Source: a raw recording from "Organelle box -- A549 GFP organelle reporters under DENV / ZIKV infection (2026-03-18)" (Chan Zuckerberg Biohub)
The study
Live A549 human lung adenocarcinoma cells, each well carrying one GFP-tagged organelle marker, were imaged in 3D on a spinning-disk confocal in two uninfected wells, one Dengue-virus well and one Zika-virus well. The collection surveys organelles and cell shape over time with and without infection.

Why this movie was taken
It is one field of an uninfected control well (A5), to be compared with infected wells carrying the same marker. Nobody chose it for what it shows, and it may be uneventful. Left: GFP-tagged ATP1B3, a plasma membrane marker, as the archive's maximum projection, which may not span the whole cell depth; gamma 0.7, fixed contrast, brightest parts can saturate. Right: label-free phase of the same field, one plane, reconstructed from brightfield. Scale 0.353 µm per pixel. Only 4 frames, at 0, 6, 12 and 18 h after the first; no clock is printed. Cells can move, divide or detach unseen between frames. There is no nuclear or infection channel, and no correction for bleaching, drift or focus. Fields of one well may overlap and are not independent replicates.

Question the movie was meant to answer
Without virus, what, if anything, changes over 18 h in the number, arrangement and shape of the cells, and in the level and distribution of the ATP1B3 signal?

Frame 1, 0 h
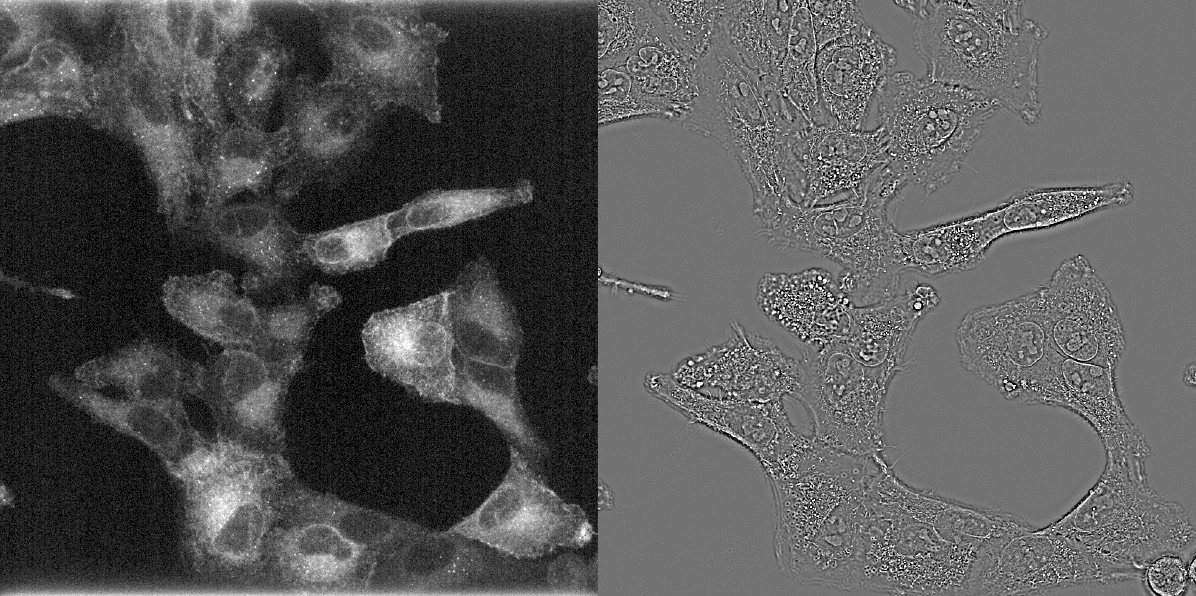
These are A549 cells, a lung adenocarcinoma line that keeps epithelial habits: the cells adhere to one another, spread as sheets, and crawl and divide into open space. ATP1B3 is a β subunit of the Na⁺/K⁺-ATPase. From other work, β subunits pair with the catalytic α subunit in the ER and help it fold and reach the surface (PMC8192048), where the pump exports three Na⁺ for two K⁺, sustaining ion gradients and cell volume. The tag can therefore report both the surface pool and protein in transit. This uninfected well asks how much cell arrangement and ATP1B3 drift over 18 h without virus.

The culture is subconfluent, with roughly 28 nuclei in view and about 40% of the field bare, its cells joined in islands and bridges around the gaps. Smooth concave free edges suggest tension along the borders, while an elongated pair extends into open space. ATP1B3 marks cell–cell contacts as thin lines, where two membranes meet edge-on, but also rims nuclei and fills a zone beside them, probably ER and Golgi; scattered puncta may be endosomes or lysosomes. Neighbours differ severalfold in brightness, so expression is probably uneven. Most cells are flat with clear nucleoli in phase; a few are packed with vesicles or droplets. Two rounded cells abut at the lower corner, one cut off by the field edge: they could be a mitotic or newly divided pair, or cells that are detaching.

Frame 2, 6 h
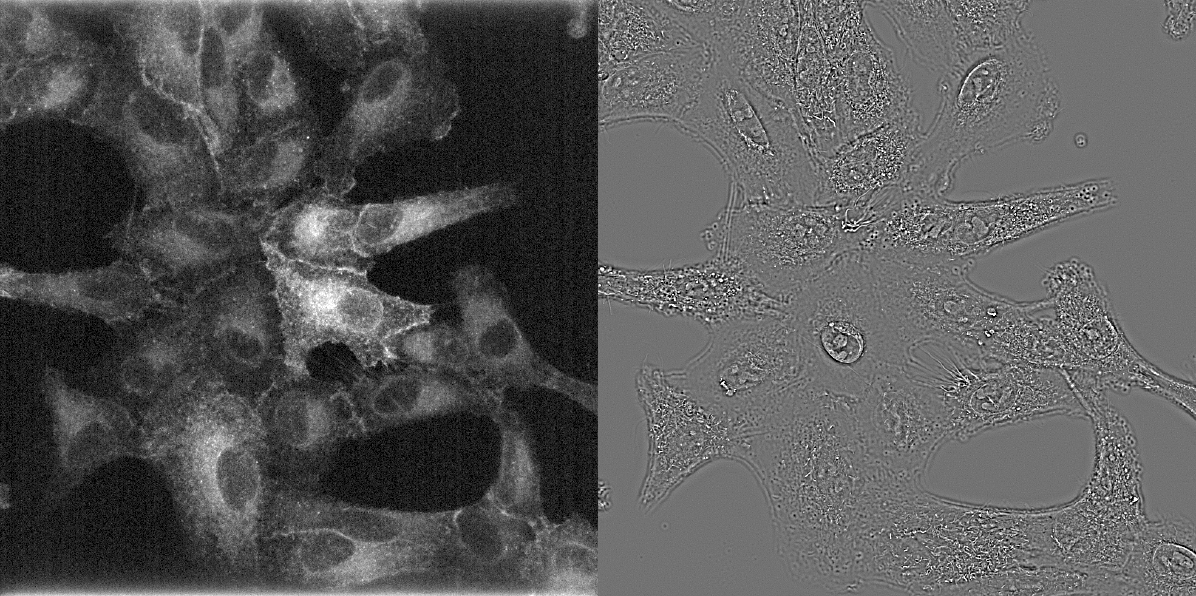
The cells are crawling into the open space and joining neighbours, so the separate islands are becoming a more continuous sheet, and bare area has fallen from about 40% to 28% of the field. The central gap has been bridged, leaving a smaller opening with smooth concave edges. The brightest cell of the right-hand island appears to have moved inward and now meets the elongated pair along a new ATP1B3-rich border; its matching brightness makes this identity likely, though six hours passed unseen. Fine strands cross a small hole beneath it, probably retraction fibres or filopodia. A cell from the left, possibly the owner of the thin process there earlier, has also reached the group. Nuclei in view have hardly increased, to about 30, so crawling and spreading account for most of this closure.

ATP1B3 still fills the perinuclear zone, while more contacts stand out and bright puncta are fewer, by roughly a quarter per unit of cell area. New membrane overlap could explain the sharper borders without extra synthesis; focus could affect both. The vesicle-packed cells are no longer recognisable, and a flat cell with an oval nucleus lies where the rounded cells were at the corner, so re-spreading, division, departure or death cannot be separated.

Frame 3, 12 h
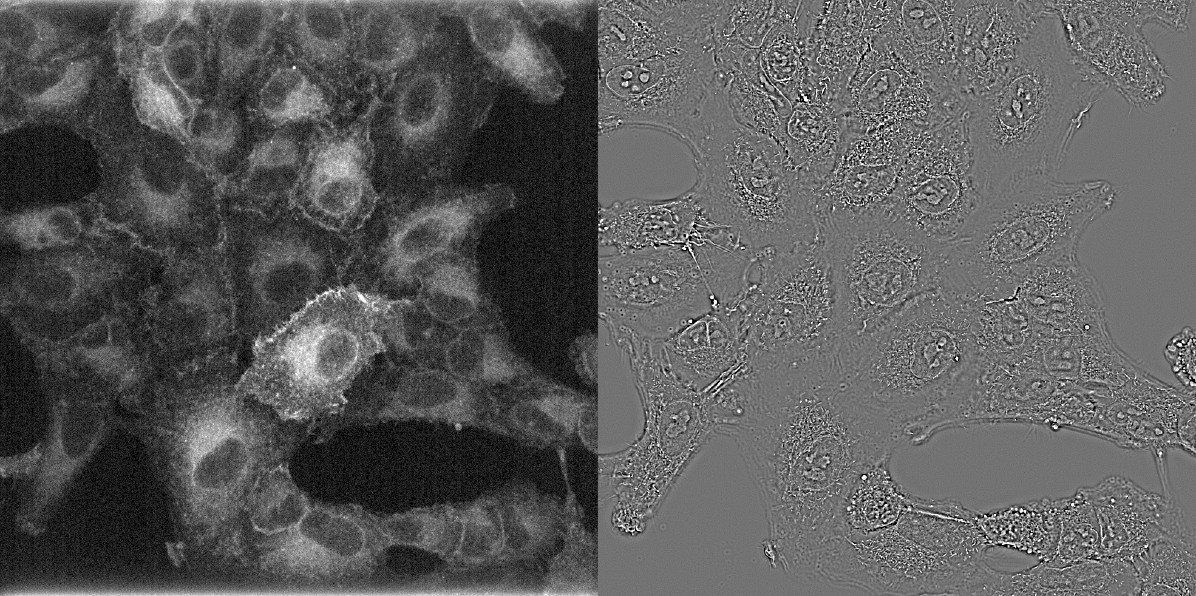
The sheet is still closing while its cells trade neighbours, and bare area has fallen to about 17% of the field. The strand-crossed hole is gone, the left gap has shrunk to about a third of its area, and cells now span the space between the upper group and the elongated pair. That pair has probably separated: matching brightness suggests one cell moved up among the upper cells while the other, less stretched, stayed at the free edge. Closure is uneven, since the lower gap has widened by about a third as its right-hand bridge gave way to a thin tether.

Nuclei have risen from about 30 to about 36, and clusters of small, similar cells lie beside the brightest cell and along the bottom. At the left, two small half-moon nuclei face each other across a straight, ATP1B3-lined boundary, as newly formed daughters often do, although a binucleate cell would look similar. Division therefore probably contributes, but no mitosis is visible and immigration could too.

The probable same brightest cell keeps its perinuclear ATP1B3, but its strongest border is now serrated, perhaps interdigitating or overlapping membrane. The free-edge cell is dimmer by about a third. Thinning as it spread or mistaken identity could explain this; bleaching is unlikely, since other cells did not fade with it. Overall, ATP1B3 has been redistributed with the contacts, with no clear shift in level.

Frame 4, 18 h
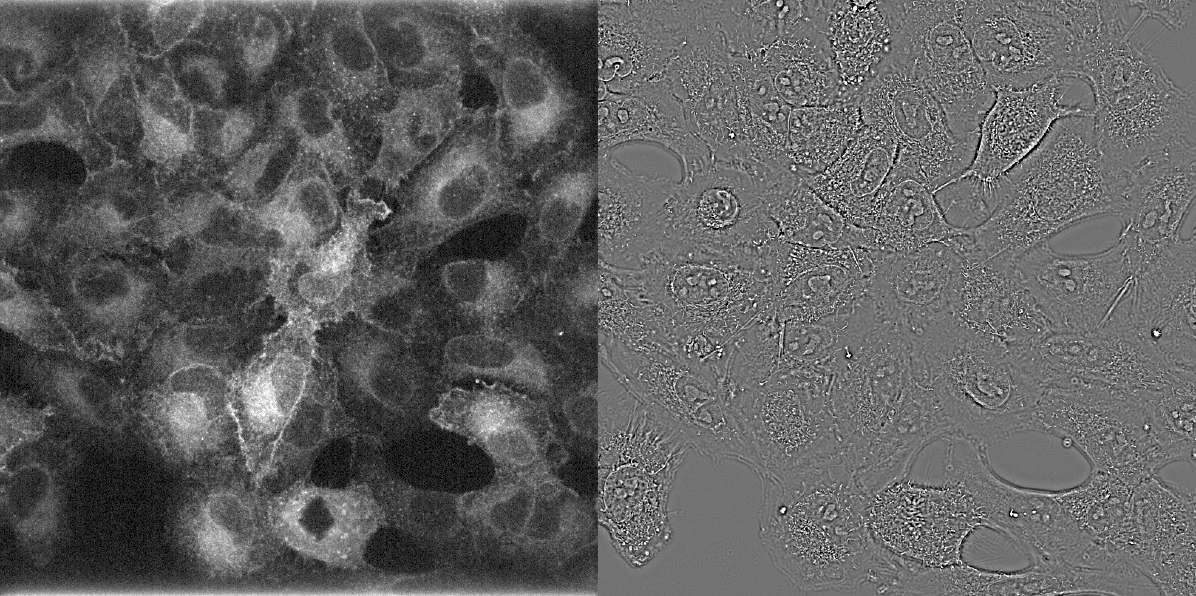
The cells have now invaded most of the large bare area on the right, leaving only about 5% of the field bare. The lower gap is also smaller, now with separate holes beside it, while the lower-left space persists, so closure remains uneven. Crawling and spreading continue, and nuclei have risen from about 36 to about 45, with division or immigration adding cells.

One division is caught in progress. Near the bottom, a thick cell has no nuclear rim or nucleoli; ATP1B3 is excluded from a sharp diamond of about 15 by 12 µm, and phase shows a coarse, high-contrast bar, probably condensed chromosomes, lying along its long axis. This is most probably prometaphase or metaphase, seen with the plate edge-on. In other human cells the spindle occupies such a membrane-free exclusion zone, with ER packed around it (PMC9066052). ATP1B3 fills the rest of the cell with no one-sided perinuclear zone, as expected once ER and Golgi disperse.

Two ATP1B3-bright cells now lie end to end where the brightest cell was. They could be its daughters, but that division was not seen; the second could equally be the bright cell of the upper group, moved about 35 µm. Its ruffled, ATP1B3-rich tip reaches a small hole beside a thick cell that has drawn itself into taut, tapering arms, suggesting active protrusion and contraction within the sheet. A round, sharp-edged body at the left overlies an ATP1B3-poor patch and may be a flat cell's nucleus.

ATP1B3 still marks borders and perinuclear zones, with scattered puncta in upper cells. Over 18 h, the uninfected culture became more continuous and changed neighbours, without a clear population-wide shift in ATP1B3 level.

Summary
A549 cells crawl, spread, divide and make or break contacts while the Na⁺/K⁺-ATPase maintains their ion gradients. Its β subunit ATP1B3 assembles with the α subunit in the ER and passes through the Golgi to the surface (PMC8192048), so the tag can report both pools. At 0 h, cell islands and bridges surrounded wide bare gaps, about 40% of the field, with ATP1B3 at contacts and beside nuclei. By 6 h, cells had bridged the central gap and the brightest cell had probably moved in to meet the elongated pair. By 12 h, that pair had probably separated and a strand-crossed hole had closed, although the lower gap had widened. By 18 h, cells had occupied most of the right-hand space, leaving about 5% bare, while the lower-left gap persisted, and one cell was most probably in mitosis. Migration and spreading closed most of the early space; later, more nuclei came into view through division, immigration or both. ATP1B3 kept its perinuclear zone and borders as contacts rearranged. Most identities across six-hour intervals are inferred.

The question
Largely answered for this field. Cell number rose, by hand count of nuclei, from roughly 28 at 0 h to 30, 36 and 45. One probable mitosis shows that division was under way, but its share and that of immigration cannot be separated. Arrangement changed most clearly: islands became a nearly continuous, perforated sheet as bare area fell from about 40% to 28%, 17% and 5%. Stretched cells became less prominent, although shapes stayed mixed. ATP1B3 stayed perinuclear and peripheral in all four frames, with new borders from 6 h and severalfold differences between cells. Its median level over cell-covered area dipped by about a tenth at 6 and 12 h and was back at its starting value by 18 h, so there was no steady loss or gain; projection, focus and saturation could hide a modest one. Three other uninfected fields, one from this well and two from another, also closed, from about 43–48% bare to 16–24%. Their median signal ended between about 20% lower and 6% higher, without a common direction, so this field closed furthest but is not unusual in level. Two wells are still few.

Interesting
First, ATP1B3-rich edges become serrated or ruffled on the brightest cell (6 and 12 h) and on a cell beside the lower gap (18 h). Folded, overlapping or protruding membrane could explain this without pump enrichment. The pattern is clear; its cause is uncertain. Minute-scale 3D imaging with a neutral membrane dye would separate these.

Second, a very bright cell is present throughout, probably the same one until 12 h, and two bright cells lie end to end at 18 h. Stable, inherited expression is possible, but another bright cell was near enough at 12 h to have moved in. Confidence is low; frequent imaging with a nuclear marker would test lineage, and sorting bright and dim cells would test stability.

Third, a thick cell at 18 h excludes ATP1B3 from a sharp diamond of about 15 by 12 µm, filled in phase by a coarse bar along its long axis, unlike its neighbours' oval nuclei. This fits a chromosome plate seen edge-on in the membrane-free spindle zone known from other human cells (PMC9066052), with the internal ATP1B3 pool pushed outside it. Confidence in mitosis is high, in the exact stage lower; DNA and tubulin labels would settle it. If right, an internal void in this marker reports division, and should not be mistaken for an effect of infection.

